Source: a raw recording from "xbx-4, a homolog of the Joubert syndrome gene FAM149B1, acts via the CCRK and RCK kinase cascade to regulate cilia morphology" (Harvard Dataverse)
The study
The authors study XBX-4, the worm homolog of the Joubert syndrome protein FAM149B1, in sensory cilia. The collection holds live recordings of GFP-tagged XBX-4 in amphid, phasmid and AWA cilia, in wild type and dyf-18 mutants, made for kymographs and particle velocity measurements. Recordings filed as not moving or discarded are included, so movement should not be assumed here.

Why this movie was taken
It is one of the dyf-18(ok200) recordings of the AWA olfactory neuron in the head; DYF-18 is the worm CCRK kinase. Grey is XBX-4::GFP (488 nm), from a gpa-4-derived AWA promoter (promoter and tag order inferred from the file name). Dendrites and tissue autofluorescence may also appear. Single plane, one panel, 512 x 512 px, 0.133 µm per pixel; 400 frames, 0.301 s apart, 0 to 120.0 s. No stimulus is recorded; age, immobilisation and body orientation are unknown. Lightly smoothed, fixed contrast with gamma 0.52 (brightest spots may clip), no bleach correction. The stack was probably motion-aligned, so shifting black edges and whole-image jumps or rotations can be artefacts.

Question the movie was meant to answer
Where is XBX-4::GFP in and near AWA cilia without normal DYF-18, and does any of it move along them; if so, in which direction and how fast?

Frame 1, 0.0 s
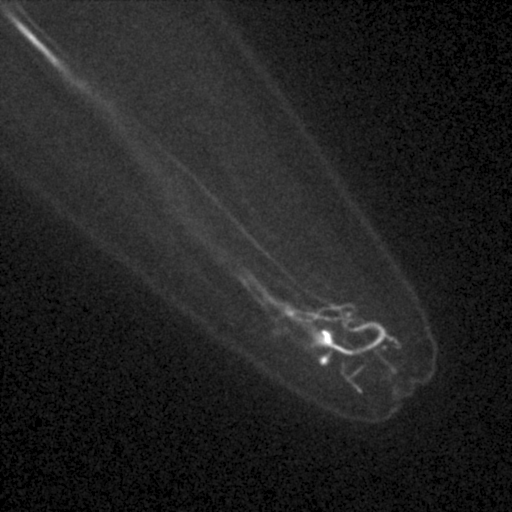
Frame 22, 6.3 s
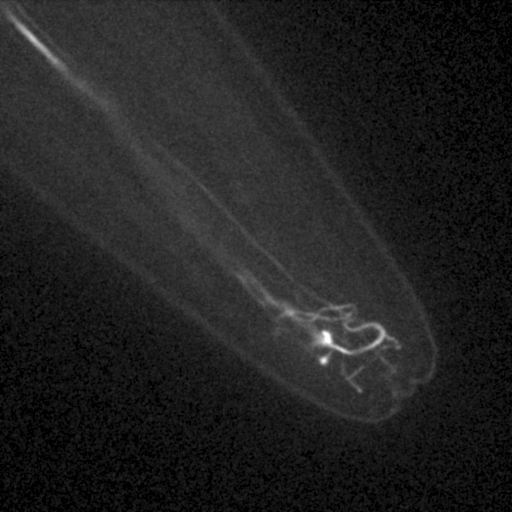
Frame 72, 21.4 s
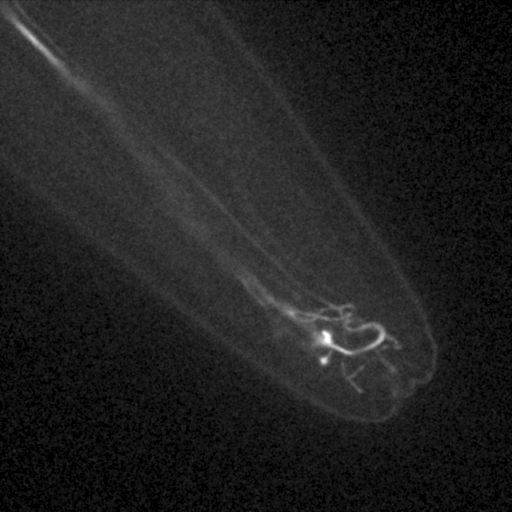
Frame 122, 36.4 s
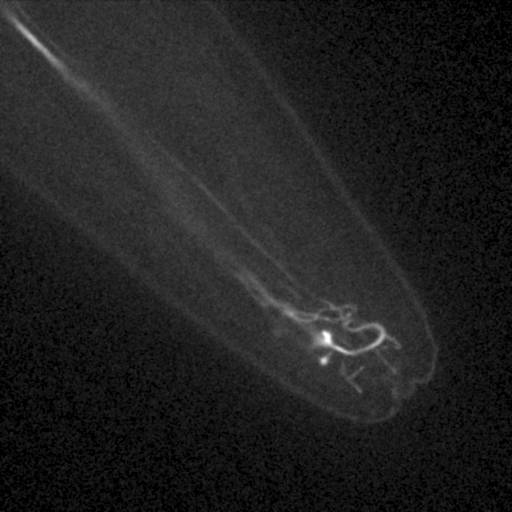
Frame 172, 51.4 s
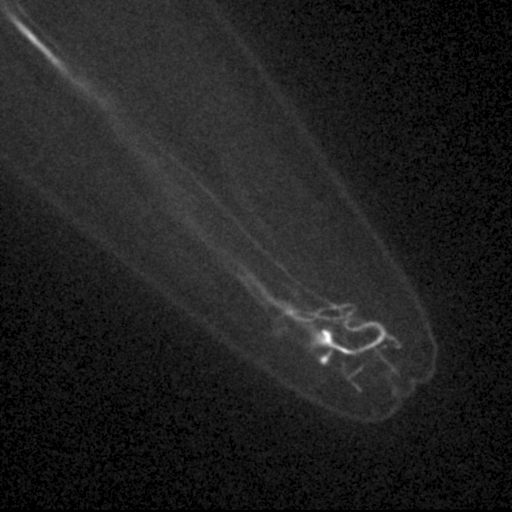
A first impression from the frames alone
A probable overlong AWA cilium makes a hairpin toward its own dendrite and stays open to long-range XBX-4 traffic. Frames: the thick trunk is about 14 µm long, and one train was followed from about 14 µm at 21.4 s, around the fold, to the dendritic spot at about 32 s. That makes one path of about 30 µm, whose shape holds for 120 s. Known: DYF-18 acts through DYF-5 to restrain cilium length and shape AWA cilia. Inference: without DYF-18, AWA may build one dominant, buckled or misrouted process instead of a compact fan of branches, yet its track remains usable around tight bends. The backward path is of interest because the cilium may have left its normal space in the sheath glia, which would affect where odorant receptors are displayed.

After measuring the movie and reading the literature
Cargo keeps moving along a folded-back cilium
In one worm lacking the kinase DYF-18, the main in-focus cilium of an odor-sensing neuron appears folded back on itself over about 27 micrometres, and protein cargo was followed one way along its outer two-thirds, round a small loop, to a bright spot that may be its tip.

What counts against the finding comes first. Correlation does not carry the signal from the base across the first fold: the 6.5-to-9.5 um step fails (r=0.03), as do direct links from 2 or 5 um to 12 um. Continuity there rests on unbroken fluorescence, a 7-to-12 um link and outward movement on both sides. The tempting long link, 12 to 26.5 um, cannot stand alone, because the reverse pair is equally strong and signal at the spot recurs about every 26.5 s.

What survives is the outer part of the path. AWA normally ends in a fan of thin branches. Here the in-focus cilium is mostly one thick process that leaves a hazy base, folds, makes a small loop and runs back toward the body, 27.3 um in plane rather than 30. From 9.5 to 26.3 um, 6 of 6 consecutive 3 um steps show forward movement and 0 of 6 reverse movement, with lag growing steadily at 1.1-1.25 um/s. Outward bias exceeds its null throughout 0-27 um. The train the reader followed is visible.

The bright spot need not be on the dendrite. Directed signal is lost there, and trains of half strength or more would have been seen just beyond. A tip or near-tip accumulation fits better, though a dim continuation is possible.

Could processing have produced this? A single plane could superpose two processes, and the mean image used for tracing cannot reveal that. Smoothing and high-pass filtering could shape periodicity, but not one-way lags growing with distance; residual motion is at most 0.35 px in the window.

Across animals, a dominant hairpin appears in 2 of 4 dyf-18 movies and 0 of 2 wild type, too few to assign it to the mutation. Traffic in the second hairpin (020) is outward but its correlations are uneven. Wild-type 048 has a thin backward branch of about 22.7 um, so neither backward routing nor a path over 20 um is mutant-specific.

Cause, motors, cell identity and any exit from the glia are untested: no marker, depth or rescue is available. The nearest paper opened, PMC9391949, already reports that DYF-18 and DYF-5 restrain AWA elongation and promote branching. The source paper was unavailable, and the deposit contains the authors' own kymographs. What may be new is modest: stepwise outward traffic along a folded-back AWA strand, in one animal. A z-stack with membrane and glia markers, scored in many animals, would decide the rest.

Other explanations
1. Two processes meeting or overlapping at the first fold (other AWA, or another cell). For: the 6.5->9.5 um step fails. Against: continuous fluorescence, 7->12 um link, outward bias on both sides. A side branch leaving at the fold could also dilute the step (inference). Likelihood 0.15.

2. Reversed polarity (spot is the base, traffic retrograde). Against: periciliary-like haze at the other end; slow-to-fast profile; no matching traffic just upstream of the spot. Likelihood 0.06.

3. The cilium continues past the spot, dim or out of focus. For: in 020 the outward share past a similar spot exceeds null (0.73 against 0.64 at 22-26 um); in this movie one of two halves at 34-40 um is marginal. Likelihood 0.3, compatible with the best explanation.

4. Ordinary AWA routing: wild-type 048 also sends a branch backward. Explains the direction, not one dominant folded trunk. Likelihood that backward routing itself is ordinary: 0.5.

5. Bending by posture or compression. Shape constant for 120 s; mounting unknown. Possible contributor, 0.15.

6. Periodic arrivals mistaken for long-range travel. True of the 12->26.5 um pair alone. Does not explain steady short steps, significant forward and absent in reverse. Likelihood for the stepwise result 0.05.

7. Registration or filtering artefact. Shifts at most 0.35 px in the window; a common brightness change gives zero lag, not lag growing with distance. Below 0.02.

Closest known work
Nearest paper opened: PMC9391949, same laboratory. It states that loss of dyf-18 and dyf-5 elongates C. elegans cilia, that DYF-5 overexpression in dyf-18 mutants inhibits AWA cilia elongation and promotes branching, and that AWA cilia lack clearly demarcated middle and distal segments. Same: DYF-18/DYF-5 control of AWA length and branching. Differs: static myr-GFP morphology; the passages read give no hairpin and no train tracking. What is left as new, if the source paper does not have it, is stepwise outward traffic along a folded-back AWA strand in one animal.

Maurya et al. 2019 (CCRK and MAK kinases in cilia branching and length): probably the primary source for the AWA phenotype, known here only as a citation; the id tried (PMC6482063, from memory) was unavailable and a title search did not return it.

PMC13126320 (opened, passages): XBX-4 regulates AWA cilium shape and length; behaviour only.

PMC11217292 (opened, passages): kinesin-II middle segment, OSM-3-only distal segment; DYF-5 loss gives excessively long cilia. No AWA hairpin in the passages read.

PMC11593760 (opened, passages): AWA distal ends embedded in glia; chronic IFT loss gives ectopic periciliary branches, a different defect.

PMC11043347 (abstract only): train assembly in chemosensory cilia.

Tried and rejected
Minimum-cost tracing missed the second loop and doubled back; a hand-set spline fixed it. The lower-strand route shows no directed power. The earlier claim resting on 12->26.5 um was demoted after the reverse pair proved equally strong and arrivals proved periodic; the high-pass filter may shape that period. Links 2->12, 5->12 and 6.5->9.5 um failed. Correlations past the spot (12->29, 12->32, 18->30 um) were not significant.

dyf-18_020: a first wider test passed only 9->15 um and failed the other seven pairs. After registration and a narrower window 4->7, 6->8, 8->11, 8->14, 11->15, 15->23 and 19->23 um reached p<=0.015, but 13->16, 16->19 and 22.5->24.5 um did not, 2->5 um peaked at zero lag and implied speeds scatter from 0.4 to 1.8 um/s, so brightness change contaminates it.

dyf-18_044: outward share above null at 14-20 um (0.75 against 0.63), barely at 2-9 um (0.61 against 0.60), not at 20-26 um; continuity unresolved. Wild-type 048: slight outward excess only near the trunk (0.57-0.60 against 0.56-0.57), none beyond 10 um on dim branches, not evidence of no transport. Literature searches returned no title or abstract on AWA hairpins.

